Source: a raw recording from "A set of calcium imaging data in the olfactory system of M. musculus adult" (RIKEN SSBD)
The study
In vivo two-photon GCaMP imaging of the adult mouse olfactory system (sensory neurons, their axon terminals, and mitral/tufted cells), comparing activity during nasal airflow and during odors at several dilutions.

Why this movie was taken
It is one trial of a series with benzaldehyde or valeraldehyde at 1:100 under continuous or periodic airflow. This one is benzaldehyde with continuous airflow in place of sniff pulses; odor, dilution and airflow are inferred from file labels, and the odor itself may be pulsed. It shows mitral/tufted cells of the olfactory bulb, inferred to be dendrites in glomeruli; the GCaMP variant is not recorded. Both panels show the same 509 x 24 µm strip (0.66 µm per pixel, enlarged 3x). Top: fluorescence, lightly smoothed. Bottom: dF/F against the 47-52 s mean, with 4 µm blur: black no change, red +30%, yellow +80%, white +150% or more, blue -25%, cyan -50%. There are 207 frames, 0.106 s apart, each the mean of 3 scans, covering 47.0-68.8 s of a 76 s recording. Odor onset is not recorded; about 54 s is inferred from other trials sampled in the series. There is no motion or bleaching correction, and the narrow strip hides neighboring tissue.

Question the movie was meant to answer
Does mitral/tufted cell fluorescence change around odor delivery under continuous airflow, and if so where, when and in which direction?

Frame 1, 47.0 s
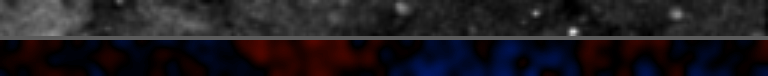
The mitral and tufted cells of this olfactory bulb are at their pre-odor baseline. These output neurons each send an apical dendrite into one glomerulus, where it branches into a tuft and receives glutamate from the axons of sensory neurons sharing one odorant receptor. Excitation lets calcium into the tuft and brightens GCaMP, while periglomerular and short-axon cell inhibition can hold the tuft down or push it below its resting level. Olfactory sensory neurons also respond to the mechanical force of airflow in other work, so continuous flow may itself set a tonic drive. The experiment asks how benzaldehyde changes output-neuron calcium on that background, without sniff-like pulses to pace it.

Hazy, brighter neuropil at one end of the strip, fading toward the middle, is probably glomerular tuft; the few compact bright spots could be dendrites cut in cross-section or small cell bodies. Calcium differs only weakly from its 47-52 s mean: one broad patch of neuropil sits slightly above it and a neighboring one slightly below. Such patches could be spontaneous, glomerulus-sized fluctuations in activity, but slight tissue movement or noise over dim neuropil would look similar, and one frame cannot separate them.

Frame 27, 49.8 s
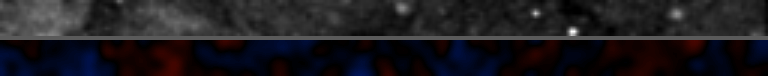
The output neurons stay at their pre-odor baseline: no part of the strip holds a calcium change, as expected this far ahead of the inferred odor onset near 54 s. The broad patch slightly above its mean at 47.0 s had slipped below it by 47.4 s. The dim mid-strip neuropil then rose weakly near 48.4 s and again near 49.3 s, but was back near its mean by 49.8 s.

Such fleeting changes weaken the idea of a lasting difference between neighboring glomeruli. They are only about 2% in size, yet they are not simply noise: opposite ends of one neuropil domain flicker together, while different domains flicker independently. Weak spontaneous activity shared by the sister dendrites of each glomerulus would do this, although small shifts in depth are not fully excluded. The brighter tuft and compact spots keep their places to within half a micrometer, arguing against sideways movement. No regular rhythm is detectable, so neither breathing nor airflow is visibly pacing these tufts. Any tonic drive from continuous airflow is already in the reference and cannot be seen here.

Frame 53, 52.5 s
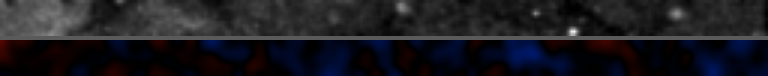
The mitral and tufted cells are still at baseline, with no sustained calcium rise or fall in the tuft neuropil just before the inferred odor onset. The dim mid-strip neuropil rises weakly near 50.3 s and is slightly below its mean by 51.6 s; the bright near-end tuft dips about 5% near 52.0 s and recovers by 52.5 s. Each domain still flickers as a unit and independently of the others, which favors weak spontaneous activity in its dendrites over random noise and gives no sign of inhibition that lasts.

The small compact profile, possibly a dendrite in cross-section, varies from moment to moment by about a tenth of its brightness but shows no trend, so nothing suggests a calcium change in it. The 52.1 and 52.5 s frames lie outside the reference window, yet show no general departure from it, so the baseline is steady enough to judge a later broad response against.

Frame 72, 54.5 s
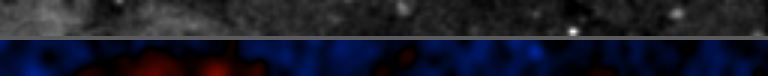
The mitral and tufted cells show no clear odor response yet, although the inferred onset near 54 s has just passed. From about 53.5 s most of the neuropil lies 2-5% below its reference mean. This could be early inhibition from periglomerular and short-axon cells, but a small depth shift or slow bleaching would do the same, and the dip is hardly deeper than earlier flicker.

The one candidate rise is in the second, hazier neuropil patch, probably a neighboring glomerular tuft, where fluorescence climbs weakly along one edge at 54.5 s. The same tissue rose at 53.1 s and was back down by 53.6 s, so only persistence would make this an odor-driven calcium entry.

The small compact profile keeps its usual variable brightness until 54.4 s, then nearly vanishes at 54.5 s while its bright neighbor holds. That single drop is well outside its earlier variation; one moment cannot separate a thin process slipping out of focus from a fall in its calcium.

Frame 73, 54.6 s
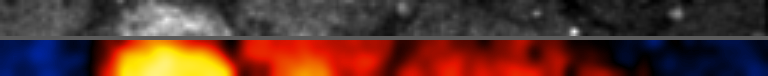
The mitral and tufted cells of the second, hazier neuropil patch have begun a strong, synchronous calcium rise, the first clear response of the trial. Within about 0.1 s their tuft climbs from near baseline to roughly double its reference fluorescence, over a domain about 80 µm wide, a plausible size for one glomerulus. Benzaldehyde-driven glutamate release from its sensory axons, perhaps amplified by dendritic excitation shared among sister cells, is the probable cause. The weak rise along its edge at 54.5 s now looks like the start.

A weaker increase, roughly 20-30% with one focus near 50%, spreads through the dim mid-strip neuropil beyond a narrow, less active gap. It could be other glomeruli, lateral dendrites or out-of-focus light from active tissue. The near-end tuft sits about 9% below baseline, slightly lower than before, and the far end barely changes, so the response is selective. Compact spots keep their positions, and a small depth shift could hardly double one tuft while sparing its neighbor.

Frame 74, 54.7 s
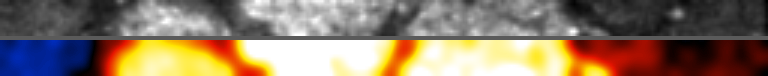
Two more glomerular tufts have joined, and the odor response now spans about three neighboring glomeruli. In about 0.1 s, the mitral and tufted cells of the mid-strip neuropil go from a weak rise to more than double their reference fluorescence, overtaking the first tuft, which climbs only slightly from its 54.6 s level. The likely cause is benzaldehyde-driven sensory glutamate reaching these glomeruli slightly later or building calcium more steeply, with sister-cell excitation probably synchronizing each tuft.

The dim mid-strip tissue resolves into two domains, each about 100 µm wide, separated by narrow dark gaps that probably hold juxtaglomerular cells and few mitral/tufted dendrites. These sharp borders favor separate glomeruli over the lateral dendrites or out-of-focus light considered at 54.6 s.

The near-end tuft is falling as its neighbors rise, from about 5% below baseline at 54.5 s to 14% below now. The small earlier dip may be drift or depth, but this quickening belongs to the odor response. Lateral inhibition could cause it, as could weaker glutamate release from its own sensory axons. The far end rises only weakly, perhaps partly through light from its active neighbor.

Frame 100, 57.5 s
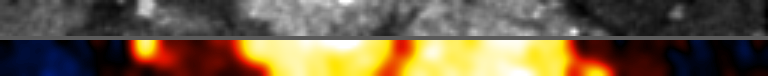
The responding glomeruli now beat together about every 0.6 s, as if driven by regular pulses of odor. Five pulses pass by 57.5 s, near 54.8, 55.5, 56.1, 56.7 and 57.3 s. At each one, calcium in the two mid-strip tufts exceeds 150% above reference, then falls to roughly 50-80% before the next. The first responder joins every pulse and leads the nearer mid-strip tuft by about 0.1 s, but its peaks shrink from about 100% to 55% and it returns nearly to baseline in between. Receptor adaptation or growing inhibition could cause that decline. The far end follows the same beat, rising about 30% at first and 15-20% later; its swing apart from less active tissue shows more than spillover light.

The near-end tuft sinks to about 20% below baseline until 55.6 s, then swings the opposite way, recovering between pulses and dropping 14-19% at each. Lateral inhibition is one explanation; in other work most suppressed tufts also received less glutamate (PMC8059884), so withdrawn sensory drive is another.

A compact profile at the first responder's edge, probably a juxtaglomerular cell body, lights up strongly from the fourth pulse. Its calcium outlasts that of the tuft beside it, as slower somatic clearance would allow.

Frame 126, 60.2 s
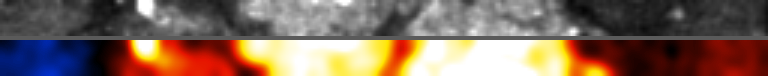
The same 0.6 s drive continues, with the near-end tuft still moving against the responders. Pulses peak near 57.9, 58.5, 59.1 and 59.7 s, and another is rising at 60.2 s. The two mid-strip tufts exceed 150% at each peak. Between pulses the nearer one falls to about 50%, while the farther one now keeps about 90%, up from 65-80% earlier, so its calcium is building. The first responder keeps losing ground: its peaks fall from about 50% to 35% and its troughs pass slightly below baseline, as adaptation or accumulating inhibition would produce. The near-end tuft drops about 15% at every pulse and returns to baseline or just above it in between.

So regular a beat, shared by several glomeruli and absent before the odor, fits pulsed odor delivery better than breathing or intrinsic bursting. Companion trials support this: with the other odor the beat keeps the same interval, and with pulsed airflow the near-end and far tufts already follow that interval before odor. Airflow pulses tied to the odor are not excluded.

The compact profile at the first responder's edge retains more calcium between pulses, staying near 100% by 59 s, so its slow clearance sums successive pulses. Opposite signs and steady profiles argue against tissue movement.

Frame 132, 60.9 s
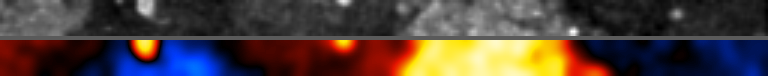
The pulsed drive has stopped and the two mid-strip glomeruli have uncoupled. After a tenth pulse, peaking near 60.3 s, the next beat due about now does not come. Mitral and tufted cells of the nearer mid-strip tuft shut down, falling from above 150% to about 70% at 60.6 s, 40% at 60.7 s and 10% at 60.9 s. Its neighbor sags to about 85%, then climbs again by 60.8 s and levels near 110%. Since GCaMP here can halve in little more than 0.1 s, slow indicator decay cannot explain that persistence; this glomerulus needs renewed or continuing calcium entry.

The first responder passes through baseline near 60.5 s and sinks about 20-30% below it, well beyond its small dips between pulses. Inhibition from periglomerular or short-axon cells, or loss of tonic drive, could cause this. The far end also dips by about 10%. The near-end tuft rises to 6-9% above baseline while the farther mid-strip tuft stays active, so its suppression followed the pulses, not that tuft's activity. Compact profiles beside the silenced tufts stay bright, suggesting slower calcium clearance or continued firing.

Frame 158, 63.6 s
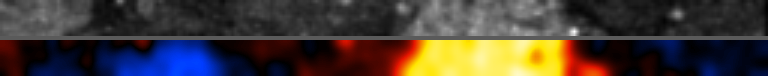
The output neurons have settled into a steady, divided state: mitral and tufted cells of the farther mid-strip glomerulus stay strongly active while its neighbors remain quiet. That tuft eases only from about 110% to 100% above reference. Because its neighbor fell within half a second, this activity probably needs continued calcium entry. Lingering odor on its own receptor or self-sustaining dendritic excitation could supply it; in other work glutamate release in some glomeruli also declines slowly after odor offset (PMC8059884). The 0.6 s beat is absent from every tuft, which fits odor offset soon after 60.3 s and argues that breathing was not the pacemaker.

The nearer mid-strip tuft slips just below baseline by 61.3 s and returns near it by 63.2 s. The first responder stays about 25% down, so its undershoot is sustained suppression, from inhibition or lost tonic drive. The near-end tuft drifts back from its small overshoot to baseline, unsuppressed by the active glomerulus.

The compact profiles beside the silenced tufts fade smoothly over 2-3 s, favoring slow somatic calcium clearance over continued firing.

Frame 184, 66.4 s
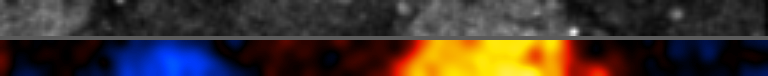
Mitral and tufted cells of the farther mid-strip glomerulus are slowly losing their drive, while the rest of the divided state persists. Their tuft declines steadily by about 7% of reference per second, from near 100% above reference at 63.6 s to 90% near 65 s and 70-75% at 66.4 s, with no swings. This glide is far slower than the earlier half-second shutdown of the nearer tuft, so indicator decay is unlikely to set its pace. Calcium entry is probably still continuing but weakening, through lingering odor clearing, receptor adaptation or fading dendritic self-excitation. Other tufts stay near baseline and compact profiles keep their places, arguing against bleaching or tissue movement.

The first responder stays about 20-25% down, with almost no recovery. Its suppression has now lasted about six seconds, so it needs sustained inhibition or a lasting loss of tonic drive. The active glomerulus has lost about a third of its plateau since 61 s with hardly any relief of that suppression, so any inhibition from it does not follow its activity closely.

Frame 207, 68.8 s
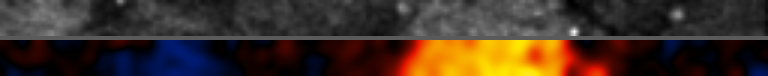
The mitral and tufted cells of the first responder are being released from suppression, while those of the farther mid-strip glomerulus stay active at the end of the movie. The suppressed tuft rises from about 21% below reference at 66.4-66.7 s to about 12% below by 67.5 s, then recovers little more. Decaying inhibition from periglomerular or short-axon cells, or returning tonic drive, would do this.

The active tuft continues its gradual decline, from roughly 75% above reference to 60-65% by 68.4-68.8 s, with no sudden fall when the suppression lifts. The timing alone therefore does not decide whether that glomerulus was the source. A companion benzaldehyde trial with pulsed airflow is more telling: there the first responder returns to baseline and above while the farther tuft stays near 95%, so activity in that tuft is not enough to hold it down. Other tufts flicker around baseline, so no general drift explains the recovery.

Over the trial, output-neuron calcium changed in both directions, glomerulus by glomerulus: several tufts beat through ten pulses from 54.6 s, one stayed up, and one rebounded below baseline. Odor valve timing was not recorded, but ten regular pulses make the delivery window probable.

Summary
Mitral and tufted cells carry the olfactory bulb's output. Each sends a dendritic tuft into one glomerulus, where sensory axons excite it and periglomerular and short-axon cells can inhibit it. Until about 54.4 s the tufts stayed at baseline, with weak flicker shared within each domain but not between domains. At 54.6-54.7 s three neighboring domains, probably glomeruli, brightened abruptly: first one tuft, then two mid-strip tufts that more than doubled their fluorescence. Until 60.3 s these tufts beat together through ten pulses, 0.60 s apart. The mid-strip tufts passed 150% at each pulse, the first responder's peaks shrank from about 100% to 32%, and the near-end tuft sank 13-22% at each pulse. When the beat stopped, the responders diverged. By 60.9 s the nearer mid-strip tuft had nearly shut off and the first responder was 20-30% below baseline, while the farther mid-strip tuft stayed active. That tuft eased gradually from about 110% to 60-65% above reference by 68.8 s. The first responder stayed about 20-25% down for some six seconds, then partly recovered by 67.5 s. Pulsed odor drive and inhibition are inferred.

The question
Largely answered. Mitral/tufted fluorescence clearly changes, in both directions and glomerulus by glomerulus. The 47.0 s frame shows baseline; 54.5 s shows the first weak rise, at the edge of the first responder. The 57.5 s frame falls between pulses: mid-strip tufts high, first responder and near end returning to baseline. At 60.9 s only the farther mid-strip tuft remains high, beside a suppressed first responder; 68.8 s shows that activity persisting and the suppression shrinking. Opposite signs in neighboring tissue and steady compact profiles argue against movement or bleaching. A second benzaldehyde trial repeats this pattern. Valeraldehyde trials in the same tissue instead excite the near-end and far tufts strongly and leave no persistent mid-strip activity, so the pattern depends on the odor. With pulsed airflow, the near-end and far tufts follow a 0.6 s rhythm before odor; under continuous airflow that rhythm appears only during the odor window. Without odor valve records or a no-odor trial, pulsed odor cannot be separated fully from flow changes tied to it.

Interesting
First, the farther mid-strip tuft stays active for over eight seconds after its neighbor shuts off, and does so in all three benzaldehyde trials checked. Lingering odor on one receptor's sensory neurons or self-sustaining dendritic excitation could explain it; slowly declining glutamate release after odor is known in other glomeruli (PMC8059884). The persistence is certain, the cause is not; imaging sensory axon terminals in the same glomerulus, with measured odor concentration, would separate them.

Second, the first responder adapts pulse by pulse, then falls into lasting suppression. Postexcitatory inhibition or lost tonic airflow drive are both possible. The farther tuft's activity is an unlikely sole cause, because in the pulsed-airflow trial the suppression ends while that tuft stays high. Blocking GABA receptors locally, or stopping airflow without odor, would test the rest.

Third, the near-end tuft moves opposite to the responders at nearly every pulse. The opposition is certain; lateral inhibition is only one cause, since suppressed tufts in other work usually received less glutamate as well (PMC8059884). Imaging glutamate on this tuft, or silencing short-axon cells, would decide. Meanwhile a compact profile, probably a juxtaglomerular cell body, joins strongly only from the fourth pulse and sums later ones, unlike the faster tuft beside it.

